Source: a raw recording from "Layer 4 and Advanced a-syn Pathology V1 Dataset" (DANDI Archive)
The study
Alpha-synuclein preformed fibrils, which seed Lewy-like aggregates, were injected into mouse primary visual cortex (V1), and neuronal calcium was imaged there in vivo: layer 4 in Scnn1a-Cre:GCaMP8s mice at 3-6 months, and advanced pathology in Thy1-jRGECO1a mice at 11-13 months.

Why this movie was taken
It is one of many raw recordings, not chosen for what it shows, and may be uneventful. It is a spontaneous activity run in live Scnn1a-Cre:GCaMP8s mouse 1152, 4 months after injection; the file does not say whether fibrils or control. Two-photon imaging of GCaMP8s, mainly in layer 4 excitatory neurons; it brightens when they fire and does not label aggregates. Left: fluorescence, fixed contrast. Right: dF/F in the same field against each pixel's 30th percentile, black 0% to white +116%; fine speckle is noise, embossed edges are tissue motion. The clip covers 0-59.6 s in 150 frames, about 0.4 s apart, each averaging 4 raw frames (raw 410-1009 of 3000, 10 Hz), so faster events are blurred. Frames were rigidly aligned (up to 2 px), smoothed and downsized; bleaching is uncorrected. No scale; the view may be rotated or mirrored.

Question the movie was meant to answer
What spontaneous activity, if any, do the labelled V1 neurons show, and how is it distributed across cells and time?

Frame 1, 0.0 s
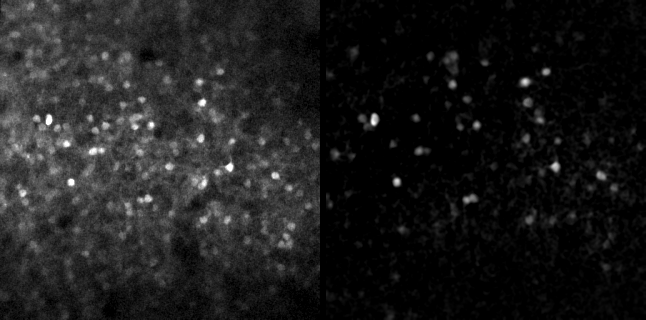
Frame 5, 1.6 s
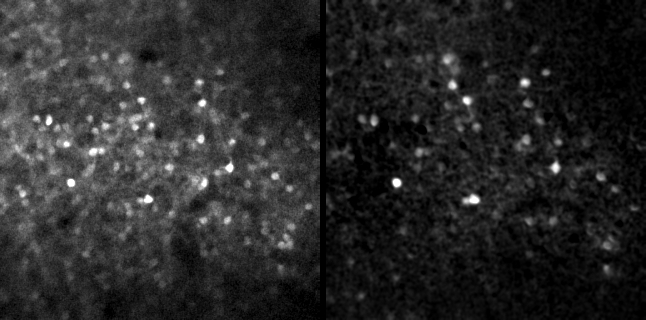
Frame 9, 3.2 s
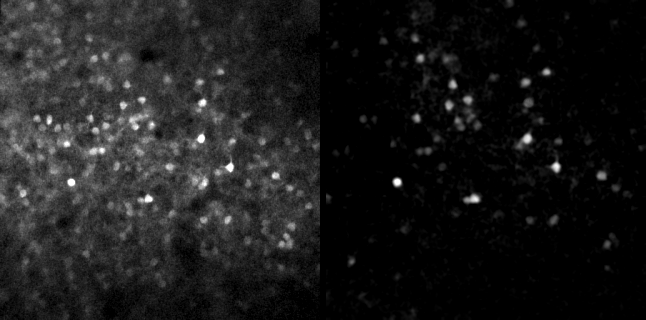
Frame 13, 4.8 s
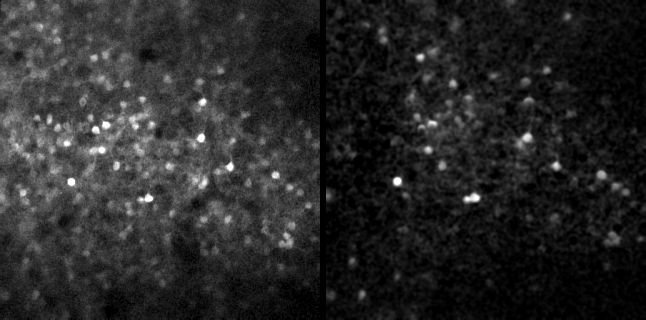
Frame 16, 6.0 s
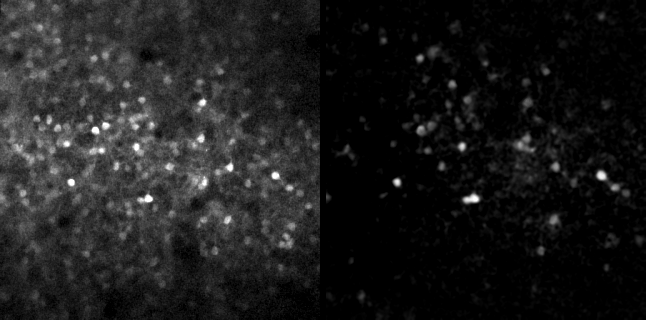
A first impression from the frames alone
Two partly exclusive sets of layer 4 neurons alternate, with some cells in both. Seen: the central column and the persistently active flank soma are bright at 0-6 s and 23-35 s and largely absent at 17-21 s and after 40 s, when other somata take over. Earlier analysis in the notes gives across-cell correlations of 0.55 and 0.47 within each set and opposition between sets. A few cells cross over: the upper member of the flank pair is strong at 0 s, 25-28 s and 47-49 s, and the lower flank pair is active at both 20-21 s and 24-29 s. Inference: these are either alternating network states linked by shared members, or two imaging depths. Small dark voids at one side of the raw image look clearer in several second-set frames (14-17 s, after 37 s), which would favour depth. The cross-over cells argue against a complete change of plane but do not exclude a shift of a few micrometres.

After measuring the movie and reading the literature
Visual cortex neurons take turns in overlapping groups
In one minute of movie from a mouse's visual cortex, 126 active input-layer neurons were grouped in time, with a largely different group taking over after a brief silence; a change of imaging depth is unlikely to be the main cause but is not ruled out, and what drives the changes is untested.

Limits first. The decisive depth test cannot be run: there is no z-stack or structural channel. A substitute built from fine structure outside active cells tracks the change of set closely (|r|=0.92), and regressing it out reduces within-set correlation from 0.38 to 0.17, still above a shuffled 0.08. Because such pixels carry neuropil and weak cells, this cannot separate activity from a small shift. A search for a returning set without hand-picked bouts was not significant (p=0.89), although its null retains each cell's own recurrence.

Seen. Of 169 somata, 126 are active and not independent. Two groups of 74 and 52 describe them better than shifted traces, at every background correction tried. A is on at 0-13 and 22-36 s, B briefly at 17-22 s and from 39 s, with near-silent gaps at 14-17 and 36.5-38.5 s. The two A bouts share 44 cells (35.6 expected) and the 17-22 s bout shares 22 with early B (9.0 expected), bouts chosen after looking. The described cross-over cells are real, and 14 to 37 of 126 cells join both sets depending on threshold.

'Exclusive' is too strong. Only the first A bout and early B avoid each other; the second A bout overlaps B at chance, and overall opposition depends on background correction.

Evidence that activity dominates: 41 dark landmarks keep their contrast, against the note of clearer voids; 28 of 28 A-only cells keep over half of resting contrast in early B, median 0.91; B cells join over about 8 s. Against: 6 of 13 B-only cells dim below 0.75 of rest in the first A bout.

Processing. The 60 s excerpt of a 300 s session makes two or three bouts look like alternation. Four-frame averaging blurs onsets below 0.4 s but cannot create 10 s bouts. Rigid alignment leaves axial motion uncorrected. Fixed contrast saturates 27 of 126 cells in over 5% of frames, which flattens amplitudes. Baseline choice affects display, not the grouping correlations.

Other movies. Synchronous set changes occur in 5 of 5, from three mice in all counting this one's. Fibril status is unrecorded.

Untested: cause. Gaze, running, arousal, screen content or internal switching all remain.

Known. The nearest paper opened, PMC11706777, describes slow spontaneous patterns in differing subsets. What is left is a layer 4 instance, unexplained for lack of behaviour records.

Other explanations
1. Two imaging depths or a few micrometres of shift: about 10% as main cause; a minor contribution may well be present. For: structural proxy |r|=0.92 and loss of over half of the excess correlation after regression; B-only dimming in A1. Against: voids, silent A-only somata, staggered onset. In three other movies, using a stricter level than my first count, most switched-off cells stay above half their earlier low level: 5 of 49, 3 of 25 and 4 of 26 fall below; in main 5 of 37. Switched-on cells below half before the switch: 4 of 23, 0 of 24, 1 of 22; main 6 of 20. Part of this is expected, because the reference level includes activity.
2. Independent slow fluctuations: rejected for grouping and switches. Not rejected for recurrence, since the return statistic is no better than shifted traces.
3. Gaze over a fixed scene: untested. Synchronous A2 offsets fit (35.6-36.8 s); gradual B recruitment fits less well.
4. Running or arousal: untested; the global silences fit.
5. Mutual inhibition between sets: not supported.
6. Fibril pathology: cannot tell; injection is unrecorded and two other mice switch too.
7. Light or laser dropout in the gaps: unlikely; void contrast is only slightly lower (0.284, 0.282), though never tested independently.

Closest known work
Nearest: PMC11706777 (Rastermap; passages opened). Spontaneous patterns in head-fixed mice in darkness last hundreds of milliseconds to tens of seconds, different subsets at different times, split by running or sitting and predicted by facial behaviour. Same: slow, differing subsets. Left as new here: only the place (layer 4 of V1) and the near-silent gaps in one clip, with no behaviour record.
PMC8376248 (passages opened): ensembles in awake mouse V1 layer 2/3 under a static blue screen. Same: V1 ensembles. Differs: layer 2/3; the passages read do not describe 10-20 s alternation.
PMC9534749 (passages opened): 66% of V1 neurons respond to saccades on a grey screen, outlasting them by tens of milliseconds. Makes gaze a candidate; those responses are brief.
PMC8643497 (passages opened): fibril-seeded mice, S1 layer 2/3, raised spontaneous activity and whisking-related correlation. No alternating sets in the passages read.

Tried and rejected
- Void measurement in a check used badly centred landmarks; redone on 41 detected dark spots.
- The count of switched-off cells 'still visible' in other movies (55/55, 35/35, 29/29) is dropped as evidence: visible cells were preselected and the threshold was lenient. Replaced by a check.
- Steady cells in those movies were few (9, 12, 17) with median contrast ratios 0.89, 0.89, 0.98, so they give weak control of plane.
- Frame differences in a check suffer integer wrap and were not used.
- The k-means antiphase measure is uninformative, because z-scored shuffled traces split in two become anticorrelated by construction.
- Field matching to the same mouse failed.
- Not possible: remaining raw frames, z-stack, pupil, wheel.

